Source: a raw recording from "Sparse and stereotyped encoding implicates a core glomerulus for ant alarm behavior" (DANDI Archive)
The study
The authors image odour-evoked calcium signals in the antennal lobe, the brain's first smell centre, of living clonal raider ants (Ooceraea biroi). They ask how alarm pheromones are represented across glomeruli and how alike this is between individuals; general odorants and paraffin oil (negative control) were also given.

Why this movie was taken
It is one recording of many, from the general odorant experiment, and was not chosen for what it shows. A 60-day-old adult worker expresses GCaMP6s in olfactory sensory neurons (ObirOrco-QF2, 15xQUAS-GCaMP6s; also ie1-DsRed); their axons brighten as calcium rises. 48% 3-hexanone is given from 2.3 to 7.3 s. Two-photon imaging of the right antennal lobe; up is lateral, right is anterior, though the picture may be rotated or mirrored. Left panel: fluorescence, dim planes brightened. Right panel: largest dF/F among planes against the first two volumes, black 0% or less to white +375%; falls are not shown, and movement or depth drift can cause speckle, patches or bright edges. Maximum projection of 8 of 33 planes (35-140 µm deep), so depth is lost; sideways movement was corrected, bleaching was not. 40 volumes, about 1.2 s apart, 0 to 47.18 s; 0.385 µm per pixel.

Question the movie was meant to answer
Does fluorescence in the antennal lobe change around the 3-hexanone stimulus, and if so where, when and for how long?

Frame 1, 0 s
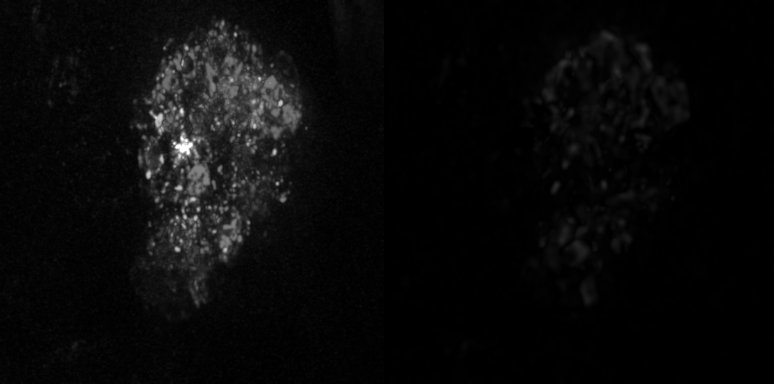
The antennal lobe is at rest, receiving only background input from the antenna, because 3-hexanone does not arrive until 2.3 s. Olfactory sensory neurons in the antenna send axons here. In insects generally, neurons carrying the same odorant receptor, paired with the co-receptor Orco, converge on one glomerulus, where they synapse onto projection neurons and local interneurons. Clonal raider ants have about 500 glomeruli, matching their expanded receptor family. Odour binding opens receptor channels, spikes travel to the axon terminals, and calcium enters to release transmitter. GCaMP6s is in these sensory neurons, so the movie reports input to the lobe rather than its output.

The resting axons already outline the lobe as many packed rounded glomeruli and bright puncta, probably terminals and axon bundles. Their uneven brightness need not mean uneven activity: expression, axon density and depth also matter, and the brightest cluster could even be autofluorescent. The dF/F signal is faint and scattered, with no glomerulus standing out; this volume helps define the baseline, so it should be near zero, and the residual texture is probably noise, slight movement or small spontaneous fluctuations.

The test is whether this strong ketone stimulus recruits a few glomeruli, many or none, and how long their calcium stays raised.

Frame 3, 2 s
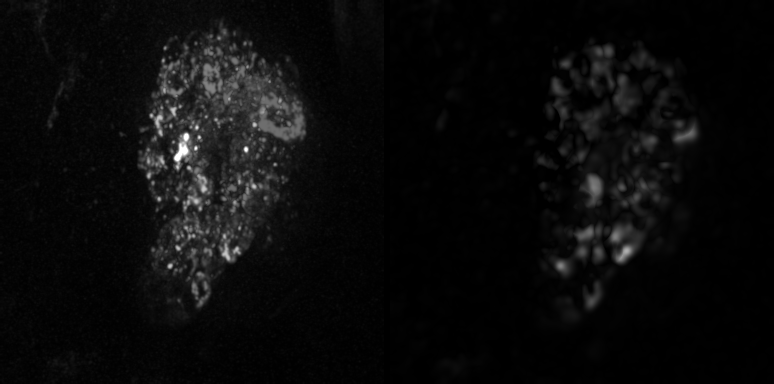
The lobe's sensory axons may be starting to receive odour-driven input, but this volume cannot show that. It falls at about the opening of the odour valve at 2.3 s, leaving little time for vapour to reach the antenna and for spikes to raise terminal calcium. dF/F does rise in patches across the lobe, most strongly in one central spot, near the medial end and in a crescent on the anterior edge.

The tissue has probably shifted in depth. A large anterior glomerulus and a small medial one now appear as rings, the brightest cluster has changed shape, and a thread outside the lobe has come into view; these changes began at 1 s, before the odour. In other insects sensory terminals often crowd the glomerular rim, so a different optical section could expose such rings without new activity. This is also the first volume outside the baseline, so displacement now registers as dF/F. A real response should persist and fill whole glomeruli.

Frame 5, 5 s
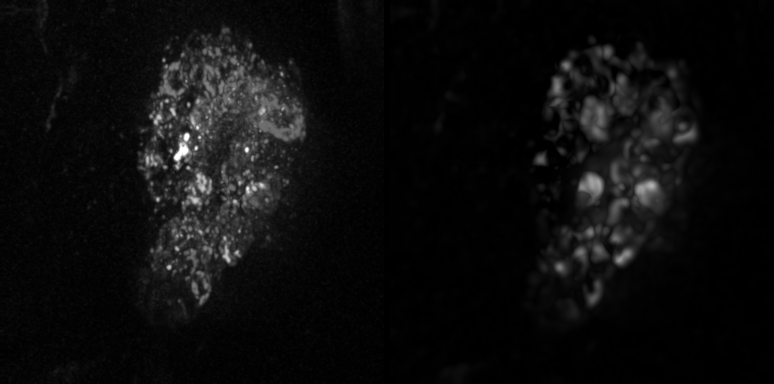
Odour-driven input has now very probably reached the lobe, and only some glomeruli receive it. Just anterior to the central spot, sensory axons that were weak and patchy at 4 s fill a whole rounded glomerulus by 5 s, and their raw fluorescence rises too. A second glomerulus-sized domain lights up lateral to the central spot, with a fainter one beside the large anterior glomerulus. These compact shapes, appearing one to two volumes after valve opening, fit calcium entering the terminals of neurons whose receptors bind 3-hexanone. The delay probably combines vapour delivery, the slow rise of GCaMP6s and the volume rate.

The central spot was already raised at 2 s and has strengthened and spread, so it may mix displacement with a real response. The anterior-edge crescent and medial patches barely change, supporting a lasting depth shift rather than odour input there. Much of the lobe stays weak, arguing against uniform recruitment.

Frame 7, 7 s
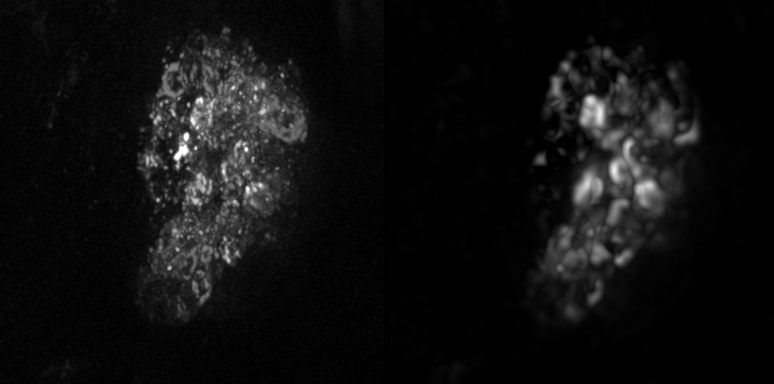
3-hexanone input is still building as the stimulus nears its end, and it is spreading through much more of the lobe. The sensory axons of the lateral domain roughly double their dF/F from 5 to 7 s, with a matching rise in raw fluorescence, so calcium is probably accumulating in their terminals. Between the central spot and its anterior neighbour, a rounded domain that was faint at 5 s lights up, along with a curved band beside it. An elongated domain beside the large anterior glomerulus gains too. Across the medial part of the lobe, dF/F about doubles and raw fluorescence rises while the anatomy barely changes, so this broad rise is probably weak odour input rather than displacement. These later rises could come from receptors that bind the ketone less well, recruited as vapour accumulates, or from slower sensory firing.

The central spot needs more care. The glomerulus that brightened when the tissue shifted at 2 s gains little more between 5 and 7 s, which suggests that its own signal is mostly positional. The new gain lies along its posterior side, where an adjacent glomerulus has probably joined the response.

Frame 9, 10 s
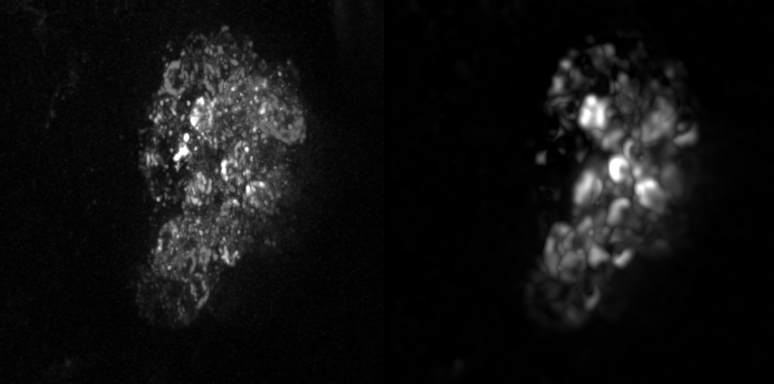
The sensory input has outlasted the stimulus: about 2.5 s after the valve closed, calcium is still rising across much of the lobe. The strongest gain is in the domain between the central spot and its anterior neighbour. Its axon terminals brighten at each volume, and a bright crescent emerges in raw fluorescence too. The lateral domain also climbs, as does the elongated domain beside the large anterior glomerulus, while the central spot holds roughly steady. Lingering vapour, continued firing after odour offset and the slow decay of GCaMP6s could each sustain this; the continuing rise argues against decay alone.

Toward the medial end, a group of adjoining compartments keeps strengthening, with clearer outlines and raw brightening. They now stand well above the level that the tissue shift alone gave them at 2-4 s, so most of this rise is probably weak, broad odour input.

The anterior neighbour and the curved band both dip at 8 s and recover, the band only partly, by 10 s, while nearby glomeruli keep rising. Two structures dipping together suggest a brief depth shift rather than interrupted input, so the band's earlier rise still counts as a probable response.

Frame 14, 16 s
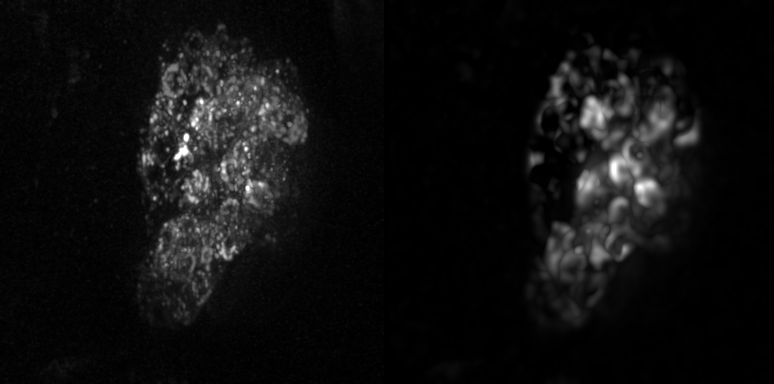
The sensory input has passed its peak and is beginning to decline, though calcium is still raised across much of the lobe more than 8 s after the valve closed. The lateral domain fades gradually from 10 to 16 s, losing about a third of its rise. The domain between the central spot and its anterior neighbour stays high until about 15 s, then dims, and its raw-fluorescence crescent weakens too. The elongated domain beside the large anterior glomerulus peaks later, near 13 s, and the medial compartments fall only slightly. This slow fall probably reflects vapour clearing, sensory firing subsiding and calcium being pumped from the terminals, with GCaMP6s unbinding adding delay.

The anterior neighbour departs from this pattern, dropping at 11-12 s and recovering by 13 s. Because this repeats its 8 s dip, depth movement is again likelier than a new burst of input. At 15 s the lobe makes a larger shift, to a position further from its baseline: rings and edges appear along the posterior margin and a medial-anterior patch becomes a hook. The central spot's weakening by 16 s coincides with this and is not good evidence of recovery. The lateral domain had been fading steadily before the shift, which makes its decline better evidence of a real, incomplete recovery.

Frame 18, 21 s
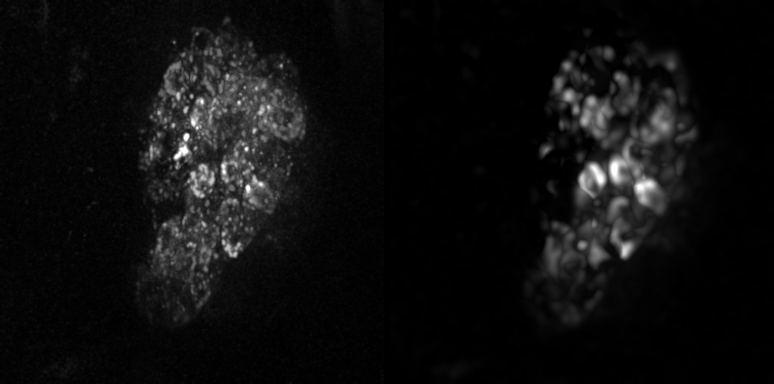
The sensory input continues to decay unevenly, with some glomeruli still holding raised calcium more than 13 s after the valve closed. The lateral domain has now lost about half of its rise and the adjoining medial compartments weaken, while the domain between the central spot and its anterior neighbour, and that neighbour itself, stay bright. Their neurons may bind the ketone more tightly or fire longer. The domain between them was nearly dark at 2-4 s, when the lobe had already left its baseline depth, so that first shift does not explain its signal; the neighbour's is more mixed.

The lobe is also moving back and forth in depth. The central glomerulus becomes a bright, sharp ring at 18 s, blurs and dims at 19 s, and returns as a ring at 21 s, matched by crisper axon terminals in raw fluorescence. The medial-anterior structure is a hook whenever the ring is sharp and a compact patch at 19 s, while the anterior-edge crescent does the opposite of the ring. The ring positions resemble the baseline anatomy least, so these swings carry the lobe further from where it started. Such repeated, reversible changes fit rocking tissue, perhaps from body movements or haemolymph pumping, rather than renewed odour input.

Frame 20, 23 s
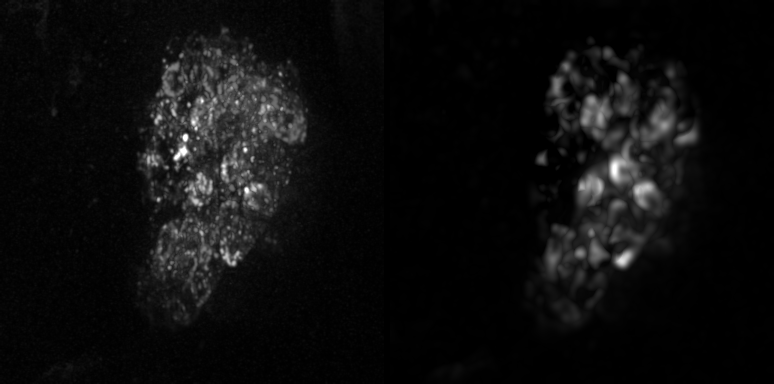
The sensory input holds almost steady, and most of what changes here is the lobe's position in depth. Between 21 and 22 s hardly anything alters. Then, within one volume, the central glomerulus loses its sharp ring and dims, its axon terminals blur in raw fluorescence, the medial-anterior hook shrinks to a compact patch and the anterior-edge crescent brightens. This repeats the opposed swing seen at 19 s, so the tissue has probably rocked back; calcium leaving one glomerulus would not reshape structures across the lobe at the same moment.

The domain between the central spot and its anterior neighbour stays bright through the shift, the neighbour dims only slightly, and the lateral domain barely changes. Signal that survives both positions is better evidence for terminal calcium still raised nearly 16 s after the valve closed, probably from lingering vapour or prolonged firing. A lasting offset from the baseline depth could still inflate it.

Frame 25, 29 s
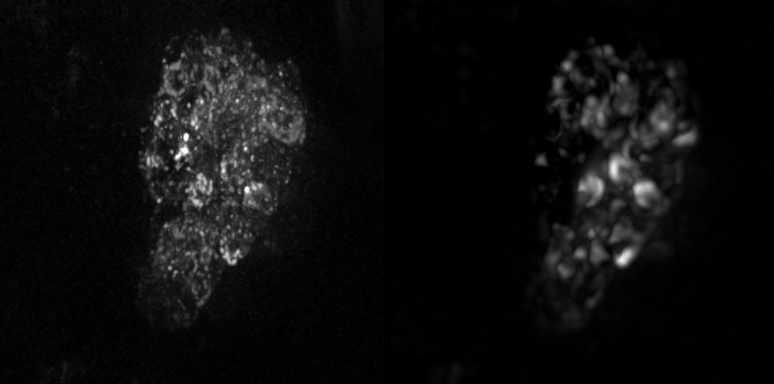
The sensory input is still declining slowly, at different rates in different glomeruli, almost 22 s after the valve closed. From 23 to 29 s the lateral domain loses about another third of its remaining rise, and the medial compartments and the elongated domain beside the large anterior glomerulus dim too. The domain between the central spot and its anterior neighbour falls only modestly, and that neighbour hardly at all. GCaMP6s itself usually decays within a few seconds, so the indicator alone is unlikely to hold signal this long. Vapour lingering around the antenna or prolonged firing could sustain terminal calcium. A fixed depth offset from the baseline could inflate the flat signal of the anterior neighbour, but it does not readily explain the gradual falls elsewhere.

The lobe rocks once more at 24 s: the central glomerulus sharpens into a ring and the medial-anterior patch becomes a hook, both reversing by 25 s, while the anterior-edge crescent weakens and does not fully return. After that the tissue is steadier. The central glomerulus dims at 27 s and partly recovers by 28-29 s, too small and brief a change to be a new response.

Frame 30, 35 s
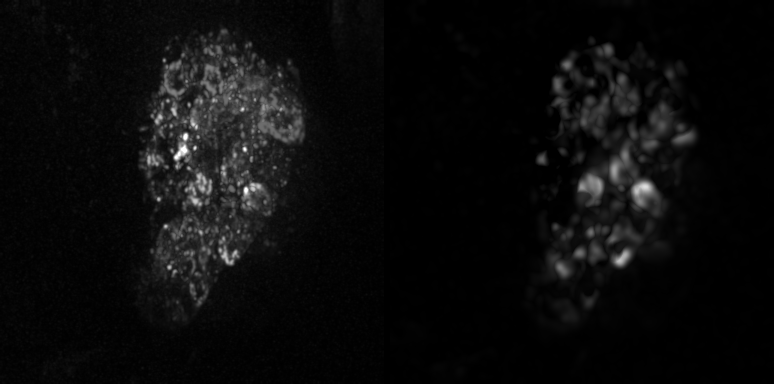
The sensory input keeps clearing from most glomeruli, with no new burst. From 29 to 35 s the lateral domain loses more than half of what remained of its rise, and the elongated domain beside the large anterior glomerulus and the medial compartments dim as well. The glomerulus between the other two bright ones in mid-lobe flickers and ends clearly dimmer. The lobe's anatomy at 35 s closely matches that at 29 s, so these losses probably reflect falling terminal calcium rather than a different section. The most anterior mid-lobe glomerulus is the exception: almost 28 s after valve closure it is about as bright as at 29 s, perhaps because its neurons respond to lower vapour levels or fire longer.

Between those two times the lobe makes another depth excursion. The posterior mid-lobe glomerulus fades by 31 s, is weakest at 33 s and largely recovers at 34 s, as its axon terminals blur and sharpen again in raw fluorescence. The most anterior one peaks at 33 s, then falls back, and the medial-anterior patch weakens into a hook, then brightens again. Changes this opposed and synchronous fit tissue rocking better than odour input, and they show that depth still affects how bright even the most persistent glomerulus looks.

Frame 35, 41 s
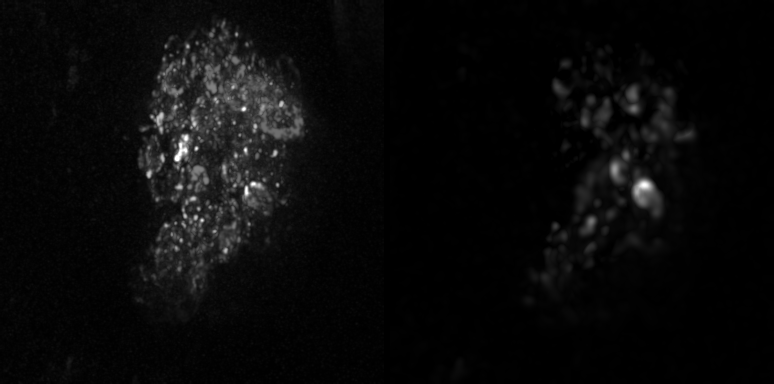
The sensory input now looks confined mainly to two glomeruli, because the lobe moves in a way that strips away most other signal. From 35 to 39 s the pattern is nearly stable, apart from a brief dip in the most anterior of the three bright mid-lobe glomeruli at 38 s. Then the posterior one dims at 40 s and is almost gone by 41 s, together with the medial-anterior patch and most medial compartments, while their axon terminals change shape in raw fluorescence.

Simultaneous clearance of calcium from so many glomeruli is unlikely. An oval glomerulus also emerges at the posterior margin in raw fluorescence without matching dF/F, so the tissue has probably returned closer to its baseline depth. The most anterior glomerulus stays bright and the one between keeps a weaker crescent, making lingering terminal calcium more credible there nearly 34 s after valve closure, though depth still affects both. The medial compartments had already lost about nine-tenths of their odour-driven rise by 39 s, so what vanishes there now was mostly the offset left by the early tissue shift.

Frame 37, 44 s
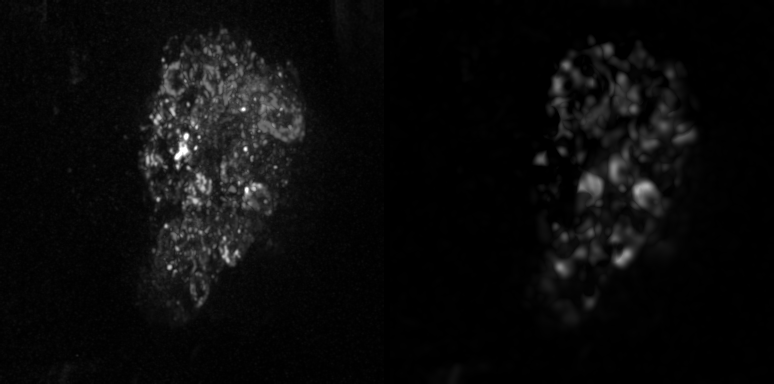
The sensory input shows no sign of a new odour response; the lobe probably settles near its baseline depth at 42 s and then swings away by 44 s. At 42 s dF/F is weak across most of the lobe, and both surviving mid-lobe glomeruli have dimmed. That volume is probably the cleaner late reading: the most anterior glomerulus still stands out about 35 s after the valve closed, so some terminal calcium may remain there, but less than its brightness at other depths implied.

One volume later, the posterior mid-lobe glomerulus, the medial-anterior patch and many lateral and medial compartments all brighten together. In raw fluorescence the oval glomerulus at the posterior margin breaks up, and axon terminals elsewhere change shape. Synchronous sensory firing could raise calcium this quickly, but would not rearrange anatomy. The posterior glomerulus's disappearance and return strengthen the view that much of its late signal, and the medial signal, is positional.

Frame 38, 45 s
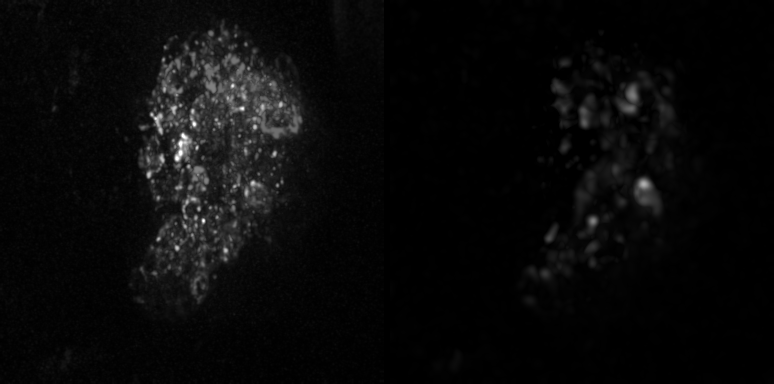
The sensory input again shows no new odour response. The lobe rocks back within one volume, and most of the signal that returned at 44 s disappears with it. The posterior mid-lobe glomerulus and medial-anterior patch lose nearly all their dF/F, and the glomerulus between the bright pair fades to a trace. In raw fluorescence the oval glomerulus at the posterior margin re-forms, which suggests the tissue is again nearer its baseline depth.

The match is not exact: two compact patches brighten in the lateral part of the lobe while axon terminals around them are rearranged. Fresh firing there is possible, but with no odour for nearly 38 s, displaced glomeruli are likelier.

The most anterior mid-lobe glomerulus alone stays clearly raised, though its brightest part shrinks to one end. Its sensory terminals remain the best candidate for lingering calcium, but the changing pattern within it shows that depth still shapes this reading.

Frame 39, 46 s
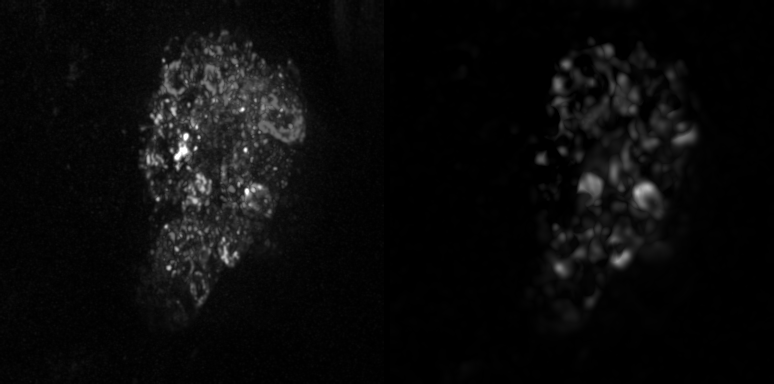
The sensory input shows no new odour response as the recording nears its end; the lobe swings in depth again. Within one volume, the posterior mid-lobe glomerulus, the medial-anterior patch and many medial compartments regain dF/F, while the two lateral patches seen at 45 s vanish, making fresh firing there still less likely. In raw fluorescence, the oval glomerulus at the posterior margin breaks up and two ring-like glomeruli appear near the lateral end, as expected when sensory terminals are cut at another level. The anterior-edge crescent brightens together with the posterior glomerulus, as it did at 44 s. Near the baseline depth both are dark; at 18-24 s, when the lobe swung further away from baseline, they opposed each other. A lobe moving among three depths could produce both patterns.

The most anterior mid-lobe glomerulus stays raised, its bright end widening into a partial ring. Overall, the best-supported response is a gradual rise from about 5 s, strongest in lateral and mid-lobe glomeruli but weaker across much of the lobe, outlasting the stimulus. Because the most anterior glomerulus is raised at both recent positions, it probably retains some terminal calcium nearly 39 s after valve closure, though displacement leaves the amount uncertain.

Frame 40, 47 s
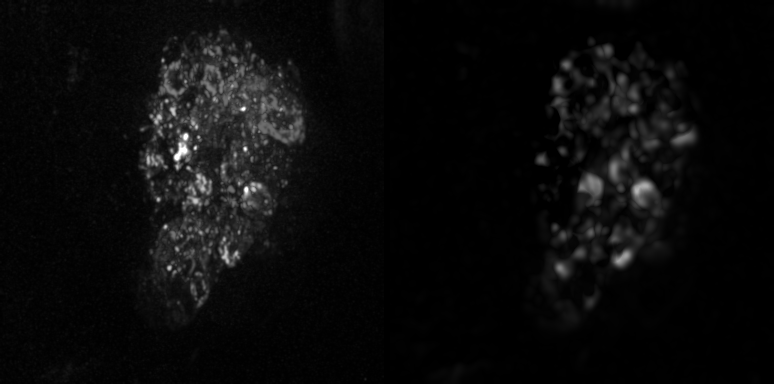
The sensory input ends without a new odour response, and the lobe nearly holds the position it reached at 46 s. The posterior mid-lobe glomerulus, the medial-anterior patch and the anterior-edge crescent barely change, and the two lateral rings persist in raw fluorescence. Only the glomerulus between the bright pair gains noticeably, its narrow band widening into a crescent. Because the most anterior glomerulus dims a little at the same moment, a small further shift in depth is likelier than renewed firing nearly 40 s after the valve closed.

The most anterior mid-lobe glomerulus is still among the brightest, so its terminals probably retain some calcium. Overall, 3-hexanone drove calcium up across roughly a third of the imaged lobe from about 5 s, most strongly in lateral and mid-lobe glomeruli and more weakly in the medial compartments. Input peaked around 10-13 s, outlasted the odour and then declined over tens of seconds, until the lateral and medial signals had nearly returned to their level at 2-4 s, before the odour response. The recording does not establish when the slowest glomeruli fully recovered.

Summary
Olfactory sensory neurons carry odour signals from the antenna to glomeruli, where spikes let calcium into their axon terminals; GCaMP6s reports this input. At 0 s the terminals show near-zero dF/F. The lobe then shifts in depth at 1-2 s, before the odour could act, raising patches of dF/F.

From about 5 s, terminals gain signal in a lateral glomerulus, a mid-lobe group and, more weakly, in many medial compartments and a domain beside the large anterior glomerulus. Calcium probably keeps building after the valve closes at 7.3 s, peaking around 10-13 s, when about a third of the imaged lobe is clearly raised and a mid-lobe terminal crescent also brightens in raw fluorescence. Lingering vapour or continued firing could explain this.

The lateral and medial signals then fall smoothly, losing half their rise by about 20-23 s and nearly all of it by 44 s. The slightly lateral mid-lobe glomerulus takes until about 30 s to halve, while the most anterior one stays raised at 47 s. Repeated depth swings from 15 s make the posterior mid-lobe glomerulus disappear at 41 and 45 s and return, so its signal is largely positional, and probably was from the shift at 2 s.

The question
Yes for whether and when it starts, only partly for how long. Fluorescence rises around the 3-hexanone stimulus, most strongly in the lateral glomerulus and two mid-lobe glomeruli, and weakly but broadly elsewhere. It starts within one or two volumes of valve opening, peaks around 10-13 s and outlasts the stimulus. Another 3-hexanone trial in the same ant shows a similar broad rise from 5 s, peaking near 8-10 s and decaying slowly. A 48% ethanol trial in this ant shows no comparable sustained rise, only brief flickers with tissue movement, some in the posterior mid-lobe glomerulus. So movement or the air pulse alone is unlikely to explain the response. In other work, 48% 3-hexanone often activates large portions of the lobe in young ants, with much weaker average responses at about two months [PMC11265976].

Duration is tens of seconds in most of the lobe, but it remains unresolved in the most persistent glomeruli because depth changes remove and restore signal. The shift at 1-2 s leaves the baseline at another depth, so edge signals are unreliable. A paraffin-oil trial was not compared.

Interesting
1. Sensory inputs follow different time courses: the lateral and medial signals halve within about 12 s of their peak, while the most anterior mid-lobe glomerulus keeps much of its rise for over 30 s, as it does in the ant's other trial. Receptor affinity or firing adaptation could differ. My confidence in the difference is moderate, because depth affects this glomerulus strongly. Elsewhere, one alarm-pheromone glomerulus responds to 3-hexanone with a slower decline in older ants [PMC11265976]; whether it is the same one is unknown. Several concentrations, with vapour measured at the antenna and volumes registered in three dimensions, would test the cause.

2. Terminals form crescents and rings within glomeruli, in raw fluorescence and dF/F at 10 s. Active axons may occupy the rim, with other neurons' processes in the core. I am moderately sure of the anatomy but unsure that activity is confined there. High-resolution stacks with a synaptic counterstain, plus fast single-glomerulus imaging, could tell.

3. The lobe rocks repeatedly among at least three positions, with reversible, lobe-wide changes in anatomy. Movement is very likely; whether body muscles or haemolymph pumping drives it is a guess. Filming the body and heart during imaging, using DsRed as a calcium-independent reference if it labels the lobe, would help.

